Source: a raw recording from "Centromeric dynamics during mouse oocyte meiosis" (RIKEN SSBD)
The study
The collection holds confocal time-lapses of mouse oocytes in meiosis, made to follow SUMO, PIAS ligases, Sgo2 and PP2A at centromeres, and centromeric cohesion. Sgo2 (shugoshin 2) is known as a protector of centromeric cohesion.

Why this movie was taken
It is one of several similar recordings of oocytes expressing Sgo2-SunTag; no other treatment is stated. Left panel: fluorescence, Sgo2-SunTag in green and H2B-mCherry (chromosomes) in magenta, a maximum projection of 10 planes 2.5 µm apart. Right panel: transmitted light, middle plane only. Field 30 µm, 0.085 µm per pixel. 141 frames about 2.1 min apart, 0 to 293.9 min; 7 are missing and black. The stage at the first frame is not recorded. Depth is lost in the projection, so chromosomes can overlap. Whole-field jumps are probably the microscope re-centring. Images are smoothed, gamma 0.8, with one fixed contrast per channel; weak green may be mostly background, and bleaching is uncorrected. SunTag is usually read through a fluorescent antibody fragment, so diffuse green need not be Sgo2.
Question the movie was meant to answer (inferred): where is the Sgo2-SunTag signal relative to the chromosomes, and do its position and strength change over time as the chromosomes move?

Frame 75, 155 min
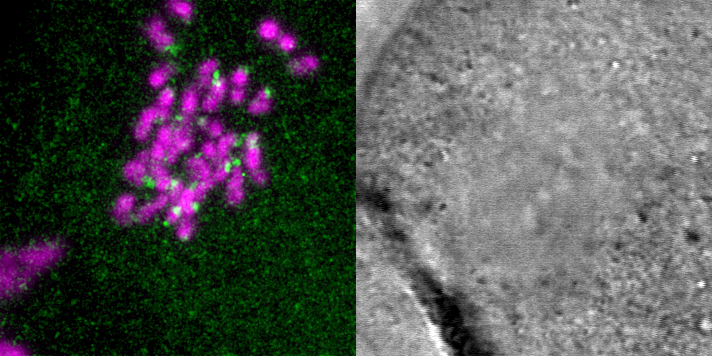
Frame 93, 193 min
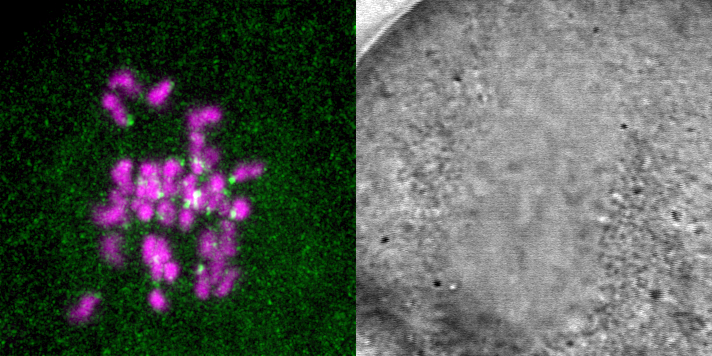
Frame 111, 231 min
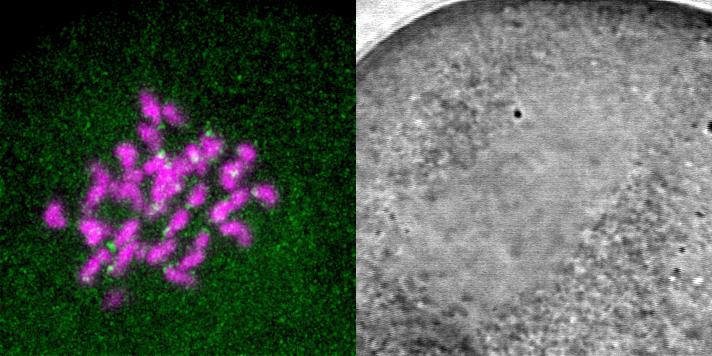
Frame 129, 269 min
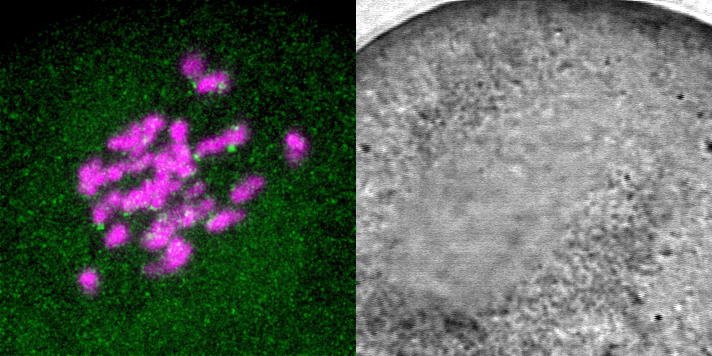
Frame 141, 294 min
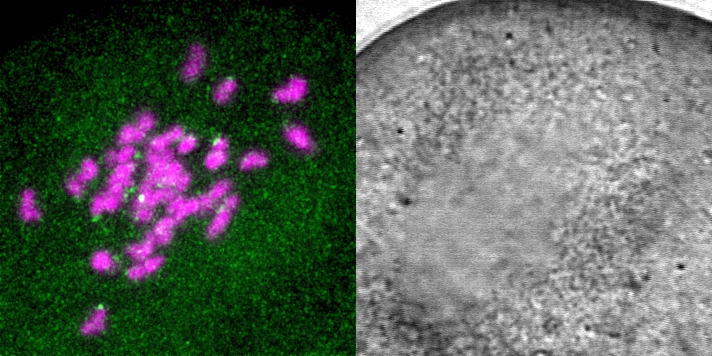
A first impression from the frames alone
Meiosis II begins with many bodies that look like lone chromatids, and no lasting plate forms. Seen: from about 155 min the oocyte holds roughly 30 or more small rods, where 20 sister pairs are expected. Free rods carry about 3% of the H2B-mCherry each (earlier measurement), near the 2.5% of one chromatid among 40. Chromosomes gather at 193 and 281 min but disperse again, and single rods sit near both spindle ends. Known: a lone chromatid cannot normally hold stable attachment to both poles. Inference: many sister pairs separated before metaphase II even though meiosis I had removed homologues apparently normally. Weak protection, reporter expression, light damage or oocyte age could be responsible.

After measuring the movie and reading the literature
Many chromatids split before the second metaphase
In one mouse egg cell, and probably a second of four filmed the same way, the first division looks ordinary, but the second begins with many chromosomes already split into single chromatids; the first cell formed no plate, unlike the two cells that kept joined pairs.

What could not be tested comes first: there are no spreads, raw stacks or treatment list, so cause and mechanism are open. The claim covers one oocyte clearly (L22) and a second probably (L24), of four opened.

In meiosis I homologues part while sisters stay joined; the oocyte should enter meiosis II with 20 joined pairs that form a plate. L22's first division looks ordinary, with bivalents, anaphase I near frame 24 and a polar body. When chromosomes become separable again at about 130 min, small rods are present, and bodies remain scattered to 294 min.

The key claim holds. L22 free bodies carry a median 3.1% of the H2B-mCherry; L10's visibly joined V-shaped pairs give 6.2% with the same code. Scaled to each oocyte's own metaphase I total, free bodies measure 0.44 in L22 and 0.37 in L24, against 0.81 in L10 and 0.75 in L11 (0.95 for in-focus bodies only). A bivalent in L22 is about 3.5 times a free body, close to the four chromatids expected.

Could the display make this? The projection hides overlapping chromatin and inflates every share, in all movies. Defocus dims bodies: L11 has some dim pairs. Saturation is heavier in L10. A focus filter and common clipping at 70% leave the gap. Smoothing cannot halve mass.

Counts limit the wording. At most 9 small bodies were isolated at once, and about 18% of detections are pair-sized. 'Many' is measured; nearly 40 singles is extrapolation from L10. Foci number per body is too noisy to prove single centromeres.

The missing plate holds in L22: the cloud stays about 3.5 um wide, while L10 and L11 narrow to about 2 um. L24 leaves the field and was not scored. The reported gatherings are not clear in the curve.

Green foci stand out less over diffuse signal in L22 and L24 already in meiosis I. That counts against a purely post-anaphase account and leaves reporter level as a real rival, though contrast differs between movies.

The likely source, Ding et al. 2018, was not readable; its title and citing text describe SUMO-dependent upkeep of cohesion through this very transition. L22 and L24 may be a perturbed group; two against two with unexplained labels is thin evidence. The nearest opened paper, PMC12436617, reports single sister chromatids at metaphase II when separase is not restrained; PMC5612927 describes them without Sgo2 or Mps1 activity. Nothing new in kind remains. The finding is real, its reading sound, and its interest low until the treatment is known.

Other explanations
1) Reporter or expression effect (about 25%): foci-to-diffuse green is lower in L22 and L24 already in MI (10.4, 6.1) than in L10 and L11 (18.3, 25.0). This fits reporter level or weak Sgo2 recruitment as well as any treatment. Against: L10 and L11 carry the same reporter; per-movie contrast and free fragment blur the number. 2) Natural cohesion loss, oocyte age or strain (about 15%): age not stated. 3) Light or culture damage (about 5%): L10 and L11 are normal under presumably the same protocol. 4) Measurement artefact, i.e. dyads edge-on, defocused or saturated (about 5%): focus filter and common clipping leave the gap; outline on its own could mislead. 5) End-on plate: L22 bodies lie beyond both ends of the core over changing views; unlikely.

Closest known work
Nearest opened: PMC12436617 (passages opened): mouse oocytes whose separase escapes cyclin B1 inhibition show many single sister chromatids at metaphase II, lost between the two divisions; same outcome and timing, different (genetic) cause, shown on spreads. It also states that SUMO and PIAS are required for pericentromeric cohesin after anaphase I. PMC5612927 (passages opened): without Sgo2 homologues segregate but sisters fall apart in anaphase I and cannot make tension-bearing attachments in MII; with Mps1 inhibited 82% of oocytes have single sisters on spreads; here Sgo2-SunTag foci are still seen. PMC8013787 (passages opened): normal MII has 20 dyads; Sgo2 persists around kinetochores as sisters separate at anaphase II, so foci on single chromatids are not surprising. PMC8629431 (passages opened): loss of dyad protection after MI; background. Ding et al. 2018 (not opened, title and citing text only). PMC5454377, PMC7617652 (abstracts only): age-related separation or SGO2 loss. LEFT AS NEW: nothing in kind; only that this recording shows it live, without a stated treatment.

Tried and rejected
LoG/watershed counts (68 at anaphase I where 40 are expected). Absolute green between movies (separate contrast). L24 as share of its MII total (clipped, merged set); replaced by scaling to its MI total. Foci per body as proof of one centromere (threshold-dependent). Exact moment of separation: chromatin is one clump from about 60 to 120 min. First L11 figures (3.5%) included dim bodies and polar body chromatin; redone with focus filter and exclusion. Saturation tested by common clipping: gap remains.

